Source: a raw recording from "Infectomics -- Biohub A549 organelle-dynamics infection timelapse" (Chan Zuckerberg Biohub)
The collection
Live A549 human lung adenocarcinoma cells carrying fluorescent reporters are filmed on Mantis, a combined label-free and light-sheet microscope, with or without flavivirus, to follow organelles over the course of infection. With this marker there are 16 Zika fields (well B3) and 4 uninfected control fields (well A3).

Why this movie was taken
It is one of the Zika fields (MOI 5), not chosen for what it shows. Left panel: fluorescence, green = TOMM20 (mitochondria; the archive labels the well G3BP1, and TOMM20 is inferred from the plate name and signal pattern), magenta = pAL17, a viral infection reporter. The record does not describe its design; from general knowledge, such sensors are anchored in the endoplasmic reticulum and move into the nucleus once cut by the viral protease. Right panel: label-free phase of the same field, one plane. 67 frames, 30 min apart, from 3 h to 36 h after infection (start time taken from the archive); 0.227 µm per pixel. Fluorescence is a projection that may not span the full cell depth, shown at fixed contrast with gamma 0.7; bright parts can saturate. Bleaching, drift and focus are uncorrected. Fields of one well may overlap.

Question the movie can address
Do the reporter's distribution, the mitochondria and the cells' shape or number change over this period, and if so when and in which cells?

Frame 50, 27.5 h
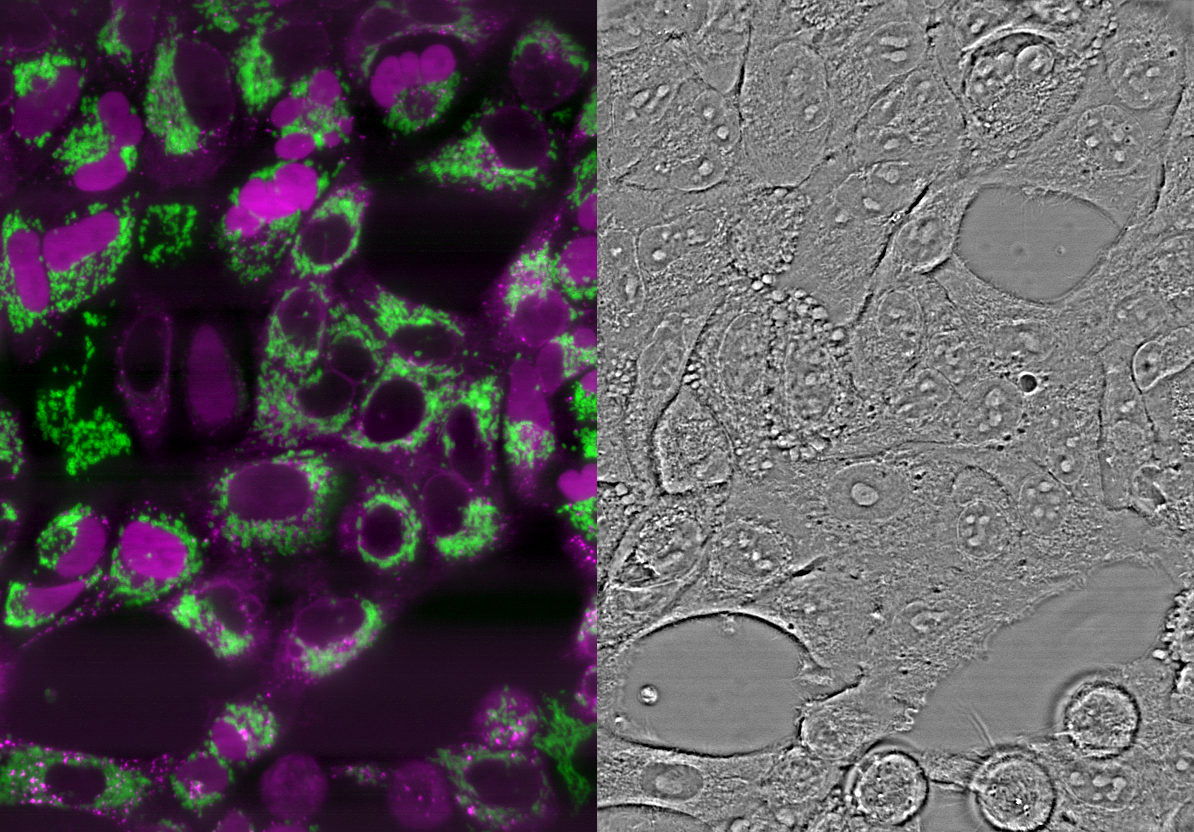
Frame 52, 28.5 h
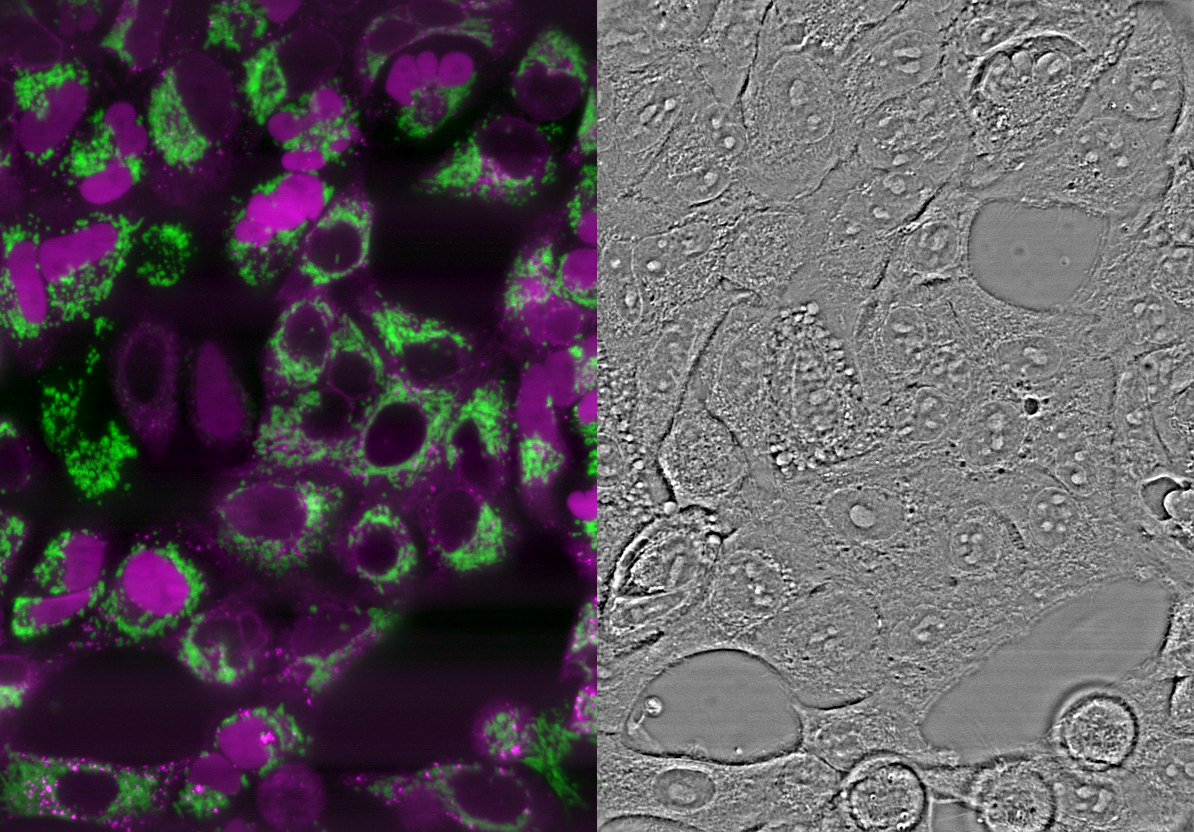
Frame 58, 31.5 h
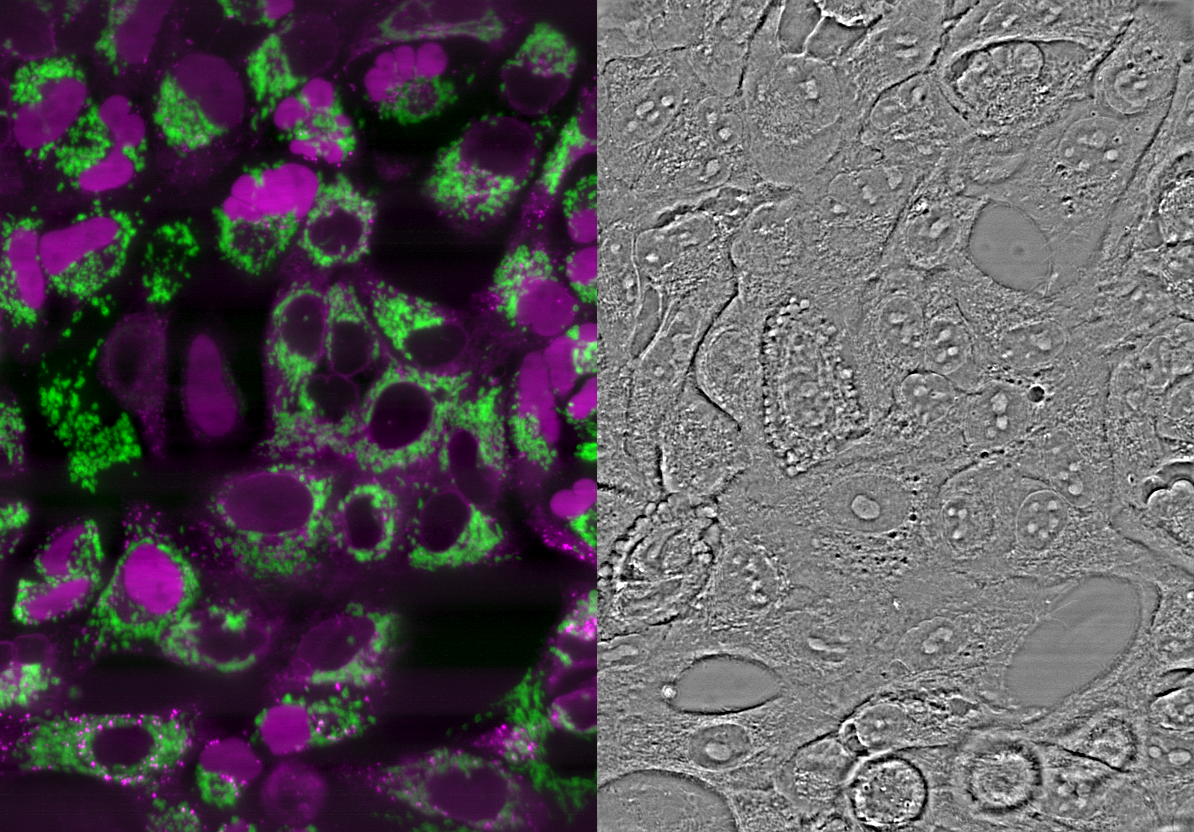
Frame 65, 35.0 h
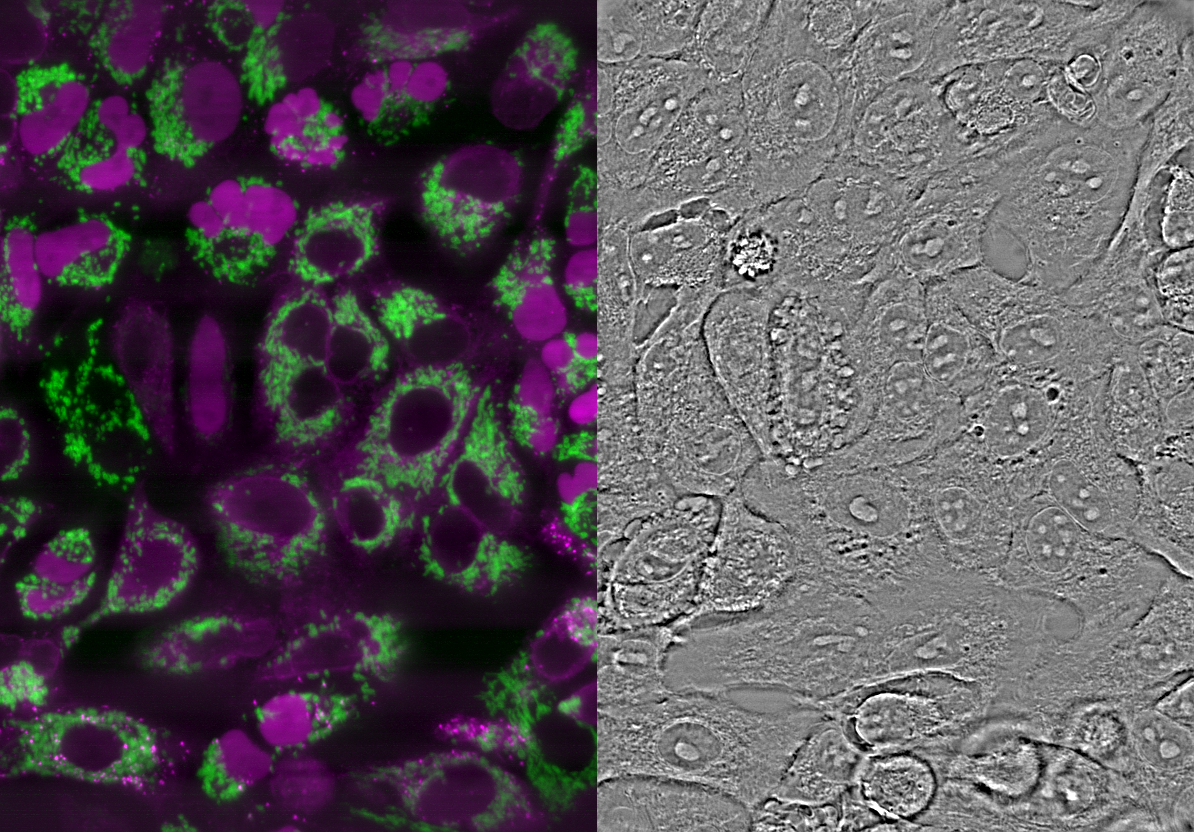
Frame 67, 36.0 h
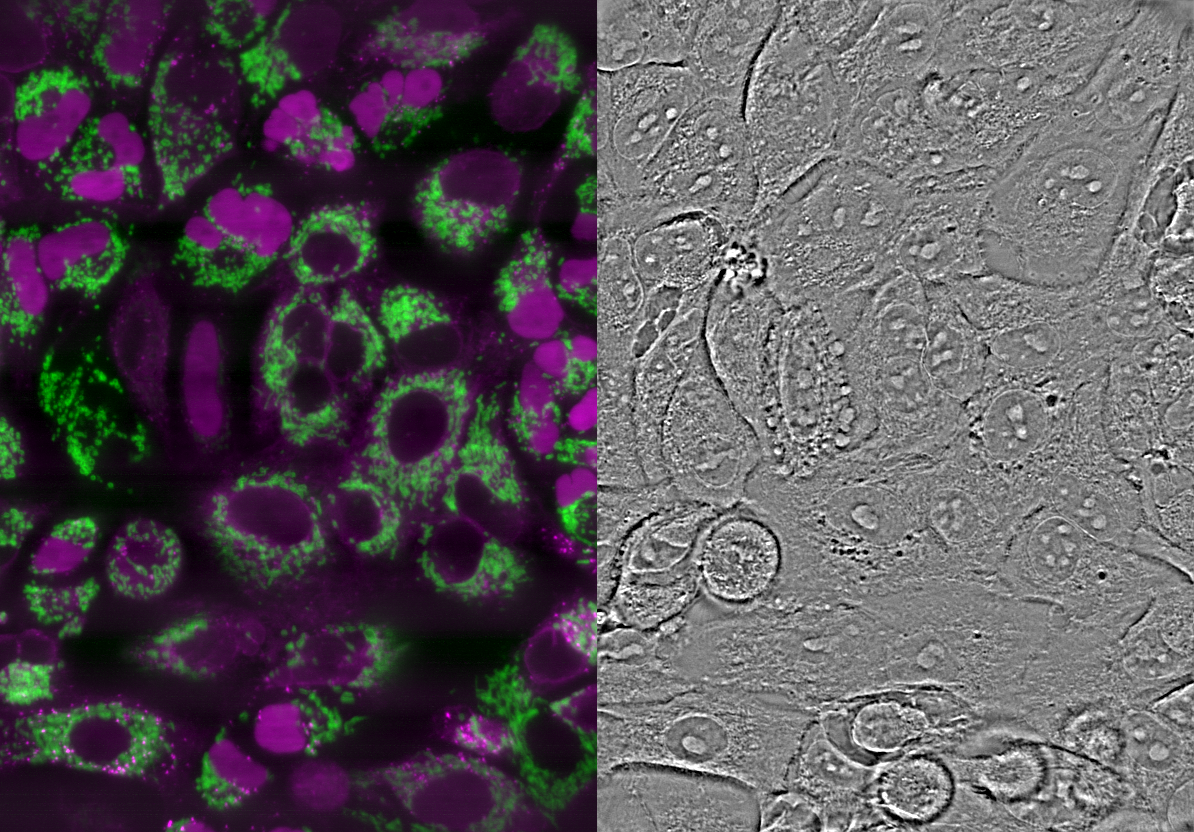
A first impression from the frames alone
Round mitochondria-poor zone forms beside a lobed, pAL17-filled nucleus. Seen: from about 30-31 h, and clearest at 33-35 h, TOMM20 mitochondria ring a small round dark area next to the filled nucleus, whose lobes sit along one side. Before about 28 h they lie there as a looser patch. The notes mention only that mitochondria stay present. Established: Zika replication compartments can form a juxtanuclear, cytoskeleton-caged zone that displaces organelles and indents the nucleus. Inference: this may be such a compartment. An enlarged centrosome/Golgi region, a vacuole or a second dark nucleus from an overlapping cell could look the same.

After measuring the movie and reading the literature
Mitochondria ring a clear patch beside infected nuclei
In 4 cells of one Zika-exposed well, mitochondria encircled a small smooth patch next to the nucleus late in infection; it resembles the known Zika replication compartment, but no viral marker was filmed, and uninfected cells show similar rings of mitochondria.

Zika virus replicates on folded endoplasmic reticulum gathered beside the nucleus. The first reader suspected such a compartment where mitochondria left a gap. No viral, ER or centrosome marker was filmed, so identity cannot be tested here, and the mitochondrial ring alone did not separate infected from uninfected cells (6 of 30 v 3 of 30).

The ring itself is real in the target cell. It is loose from about 30 h and compact at 32.5-36 h, around a core 4-6 um wide with TOMM20 at 20-40% of the ring. The phase plane shows a smooth, granule-edged oval at the same place, without nucleolus or vacuole edge. Agreement between two kinds of image over about eight frames argues against projection alone, though a focus jump did make a one-frame ring in another movie. Two parts of the story fail: the nucleus was already lobed at 4-9 h and did not bend progressively.

Counting smooth granule-ringed zones at 33.5 h gave 4 cells in three Zika movies (one target, three in field_B_3_000000, none in field_B_3_003000) and 0 of 46 nuclei in two uninfected movies. The count was unblinded, from one well each, and too small to establish a difference.

Two of the cells in field_B_3_000000 were followed. In both the nucleus bent round the zone: solidity 0.97 to 0.76 in one, about 0.93 to 0.82 in the other. Reporter signal in the core fell several-fold, which sensor cleavage or bleaching could also produce. But one core was already poor in mitochondria at 12.5 h, as open as at 33.5 h. The zone is therefore an existing site, not a hole made late by the virus. Control cells show rosettes too, once in the notch of a bean-shaped nucleus, usually with reporter puncta in the middle, and their phase smoothness overlaps the target's.

My best inference, about 55%, is the known viroplasm growing at the centrosome/Golgi site; an ordinary centrosome/Golgi zone stays at about 33%. The nearest paper opened, PMC8699624, describes toroidal compartments round the centrosome beside bean-shaped nuclei by 24 h. PMC13288479 shows one-sided clusters at the organising centre in A549, with mitochondria condensing there in West Nile infection. What is left as new is a label-free live view of mitochondria and nuclear bending, in a handful of cells from one well. A dsRNA or NS3 stain with a centrosome marker would decide it.

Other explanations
(a) Ordinary centrosome/Golgi zone with mitochondria around it, not virus-made (about 33%). For: control rosettes exist, including one in the notch of a bean-shaped nucleus (A_3_001000); ring scoring 6 of 30 v 3 of 30; the hole pre-dates infection signs (target frame 1; upper cell 12.5 h). Against: control centres keep reporter puncta (centre/ring magenta 0.96, 1.28, 1.36, 1.14 in three cells, plus a badly placed 1.06; late infected 0.55-0.88 but also 1.35 and 1.19 at frame 54). That ratio is biased because the infected ring can include bright nucleus. Control phase ratios 0.58-1.16 overlap the target's.
(b) Projection or focus (about 7%). A ring did appear for one frame through a focus jump in field_B_3_003000. Against here: about 8 successive frames, and agreement with the phase plane.
(c) Dim overlapping nucleus (about 3%): no nucleolus or rim. (d) Vacuole (about 2%): no refractile edge, mitochondria inside.

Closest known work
Nearest: PMC8699624 (opened, passages read): in SNB-19 cells Zika gathers ER into one compartment beside the nucleus in 79% of infected cells at 24 h (60% toroidal), the nucleus typically bean-shaped, centrosome at the core. Same place, shape, nuclear bend and timing. Differs: ER/viral markers, mostly fixed; no mitochondria in the passages read.
PMC13288479 (opened, passages read): in A549, Zika and West Nile vesicles cluster on one side of the nucleus at the MTOC inside a vimentin cage by 30 h; in West Nile infection mitochondria condense and co-localise there. Differs: fixed; co-localisation, not a ring round a clear core.
PMC10754076 (opened, passages read): live ER clusters converge into perinuclear compartments of 50-300 um2; the core here is about 15-30 um2.
PMC13517270 (opened, passages read): restates toroidal shape in 96% and Golgi association; NS3 alone makes a similar body.
PMC7708840 (abstract only): dense central ER matrix.
Left as new: only a label-free live view with mitochondria, in 4 cells.

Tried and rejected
Ring detector: after filtering, 9, 13 and 1 hits in the three Zika movies against 16 and 15 in two controls, i.e. more in controls, but dominated by intercellular gaps and nuclei. Partly blinded green-only scoring: 6 of 30 v 3 of 30, inconclusive. Blinded phase scoring, 28 infected v 30 control crops: two unequivocal hits, both one infected cell. Unblinded count: 4 cells v 0 of 46. Onset search over the whole window failed. My earlier claim that the core clears only after sensor filling was tested and dropped: the core was already poor in mitochondria at 12.5 h. Some hand-placed centres missed the zone (other2 frame 57; lower cell frames 10, 20, 30 in a check give 1.4-2.8) and are not used as evidence of later opening. The candidate in field_B_3_003000 proved to be one focus-shifted frame.

